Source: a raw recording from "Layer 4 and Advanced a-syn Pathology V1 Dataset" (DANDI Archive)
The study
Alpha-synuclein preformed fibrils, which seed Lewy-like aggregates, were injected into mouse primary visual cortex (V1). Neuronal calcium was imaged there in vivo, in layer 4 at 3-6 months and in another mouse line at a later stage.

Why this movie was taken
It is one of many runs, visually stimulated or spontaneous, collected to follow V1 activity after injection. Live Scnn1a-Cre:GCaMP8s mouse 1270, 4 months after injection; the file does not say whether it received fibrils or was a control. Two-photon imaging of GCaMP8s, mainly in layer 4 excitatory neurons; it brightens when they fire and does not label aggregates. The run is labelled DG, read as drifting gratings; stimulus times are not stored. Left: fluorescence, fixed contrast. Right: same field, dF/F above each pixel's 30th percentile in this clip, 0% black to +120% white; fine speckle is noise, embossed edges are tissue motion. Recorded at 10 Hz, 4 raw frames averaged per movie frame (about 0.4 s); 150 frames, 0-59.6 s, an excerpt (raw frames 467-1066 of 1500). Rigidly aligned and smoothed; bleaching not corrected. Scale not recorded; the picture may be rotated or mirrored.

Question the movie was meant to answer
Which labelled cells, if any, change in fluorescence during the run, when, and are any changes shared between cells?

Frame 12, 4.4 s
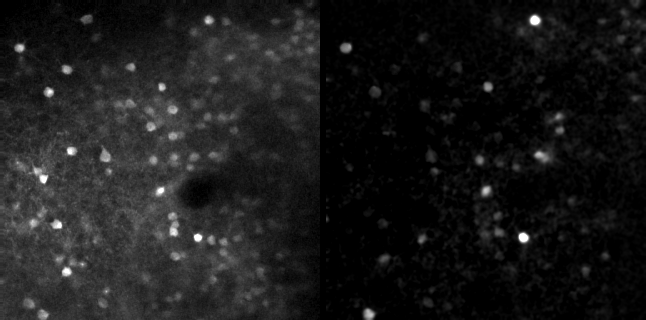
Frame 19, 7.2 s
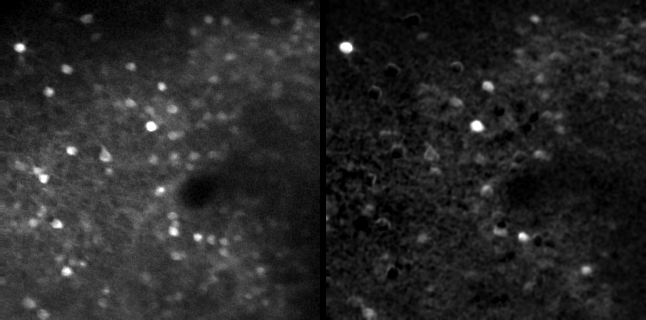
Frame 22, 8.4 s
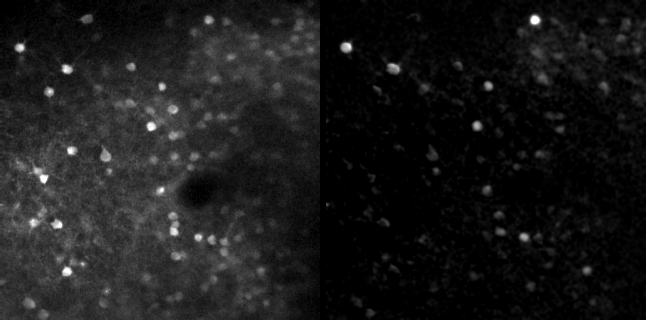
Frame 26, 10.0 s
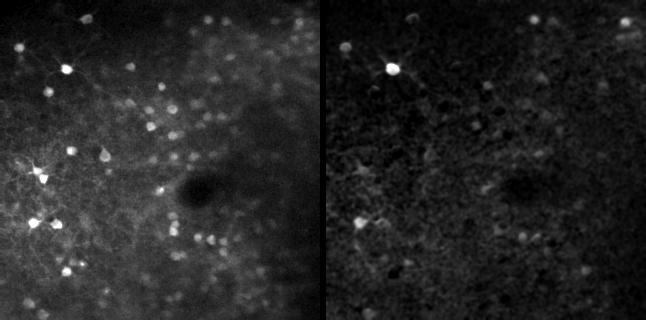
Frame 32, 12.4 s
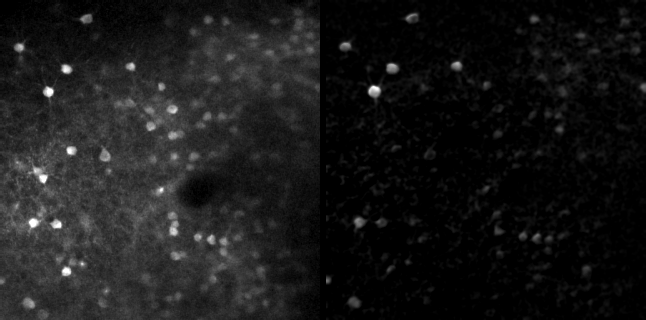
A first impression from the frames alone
Neuropil falls abruptly about every 4 s, far more than bright quiet somata. The notes measured neuropil drops just after multiples of 4 s (4.4, 8.4, 12.4, 36.4, 44.4, 52.4 s), often largely within one 0.4 s step, while bright quiet somata lost only 2-5%. A repeating grating is the likeliest cause. The notes excluded a change in excitation light but not added stray light from the stimulus screen, which would also lift dim neuropil by a larger fraction than bright somata. The frames argue against that: in high-neuropil frames (1.6, 2.0, 4.0, 10.0 s) the vessel stays darker than its surroundings in dF/F, whereas stray light should raise the dimmest tissue most, unless detector offset dilutes it. If neural, fine processes report the shared drive while few somata do.

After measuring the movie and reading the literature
Visual cortex glow follows a four-second clock
In all four grating runs examined and in neither of two spontaneous runs, the diffuse glow between nerve cells in mouse visual cortex varied on a 4-second beat, which about a fifth of cell bodies also followed, most simply because both respond to a repeating visual stimulus.

Visual cortex seen through a calcium indicator holds cell bodies and, between them, a glow from fine processes in and out of focus. The first reader saw this glow fall about every 4 s while bright, quiet somata hardly changed, and concluded that few somata share the drive. The fall and its clock are real here; the last conclusion is not supported.

What is missing comes first. Stimulus times are not stored, so the cause is inferred. One of four grating runs, 855, has the 4 s period but not a repeatable fall: 7 of 15 held-out steps are negative. Large falls also occur off the clock in the main movie (5 of 14).

In the main movie the best period is 4.00 s, and 14 of 14 held-out steps are negative, averaging 9.7%. All three other grating runs give 3.98-4.02 s, and neither spontaneous run shows it. Adding the grating folds to the spontaneous traces was detected in 75 of 80 trials, so that absence is informative. All six clips had the same four-frame averaging, alignment and excerpt length; that processing alone therefore did not make the rhythm, although averaging blurs how abrupt the fall is, and clipping exaggerates the steadiness of the brightest cells.

Cell bodies give the strongest evidence for a neural clock. With neuropil regressed out, 214 of 951 somata in grating runs still fold at 4 s, at differing phases, against 14 of 387 in spontaneous runs and 10-32 of 951 at other fold lengths. Contamination cannot explain those cells, though it may explain many others. Discrete onset counts were not locked.

Screen light would remove equal units everywhere; dark and bright diffuse pixels differ three- to sixfold in four of four grating runs. The reader's dF/F argument for this was an effect of display damping: vessel and surround lose 8 and 9%. Gain predicts larger losses in bright cells; 109 of 141 fall short, but only 56 reject it individually. Lateral motion explains 5%; a discounted regression with image correlation explained 76%, and axial movement was not measured. Blood absorption is known under gratings (PMC12119086) and lacks a control here.

Strong, coherent grating responses in neuropil were already reported in layer 2/3 (PMC5519560). What is left as new is a mainly layer 4 example and a recovered stimulus clock. Whether the fall is offset, suppression or the end of one grating is untested. Nothing here bears on alpha-synuclein, because group identity is unknown.

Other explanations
1) Added screen light (test run: absolute steps). Predicts equal steps. Main: vessel core -7.0, ring -21.4, dark corner -6.3, left neuropil -26 units. Darkest 5% against brightest 25% of diffuse pixels: -8.5/-30.5 (080), -4.6/-13.5 (081), -9.6/-42.5 (855), -4.3/-25.6 (358), unequal in 4 of 4. Intercept -3.9 units, so a small additive share is possible. Main cause: 3%. The reader's dF/F vessel argument fails: vessel -8.1%, ring -9.3%; the panel damps dim pixels.

2) Laser or detector gain (test run: unsaturated bright cells). Across 4 grating runs 109 of 141 step less than gain predicts; 56 of 141 reject gain at 2 SE, 85 do not. Cell-specific phases are not predicted. 2%.

3) Haemodynamic occlusion (no GFP control, cannot be run). Known to dim gratings recordings (PMC12119086), and vessel and neuropil behave alike here as that paper saw for sensors dominated by it. Speed, 10-15% size in one 0.4 s frame and cell-specific phases argue against. 4%; a minor share is open.

4) Movement or focus. Lateral shift and speed explain 5%. Axial movement was not measured; the spread of bright somata falls 1-4% at the drop, as background loss could also cause. 3%.

5) Intrinsic 0.25 Hz rhythm. Exact common period in 4 runs, absent in 2 argues against; only two, dimmer spontaneous clips. 1%.

6) Neuropil contamination as the whole somatic signal: rejected for 214 of 951 somata, still likely for many others.

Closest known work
Nearest: PMC5519560 (opened): two-photon imaging in mouse V1 layer 2/3; neuropil responds to moving gratings more strongly, reliably and coherently than nearby somata. Same phenomenon; different layer, indicator and 0.5-0.6 s gratings with known times, no fibrils. Left as new: only a GCaMP8s, mainly layer 4 example and the inferred 4 s clock.

PMC6971207 (opened): Scnn1a-Cre layer 4 endoscopy; neuropil and somatic responses change oppositely with familiarity.

PMC7092962 (opened): about 90% of layer 4 cells respond to gratings; vessels used to estimate out-of-focus contamination (0.35-0.72). The vessel-to-ring ratio here is about 0.33-0.38.

PMC12119086 (opened): gratings lower GFP fluorescence through blood; a rival.

PMC8643497 (opened): synuclein seeding and cortical calcium; neuropil only as a correction.

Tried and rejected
My first submission said dim somata share the beat largely or wholly as contamination; a check rejects that for 214 of 951 and the claim is withdrawn. Simple soma-minus-neuropil gave 311 of 951 locked in grating and 14 of 387 in spontaneous runs, but may over-subtract, so regression is preferred. Somatic onset counts: not locked in any of 6 movies. 8 s alternation: p about 0.02 in 080 and 855, 0.47 in 081, 0.15 in 358, uncorrected for four tests; a lead only. Half-clip fold match ranks first of 10 shifts in 3 of 4 grating runs, fourth in 855. 081 is the weakest period (p=0.013) and its ordinary spectrum peaks near 0.19 Hz. One script failed. Full 1500-frame runs were not available. Cell 43,178 was untestable (saturated).

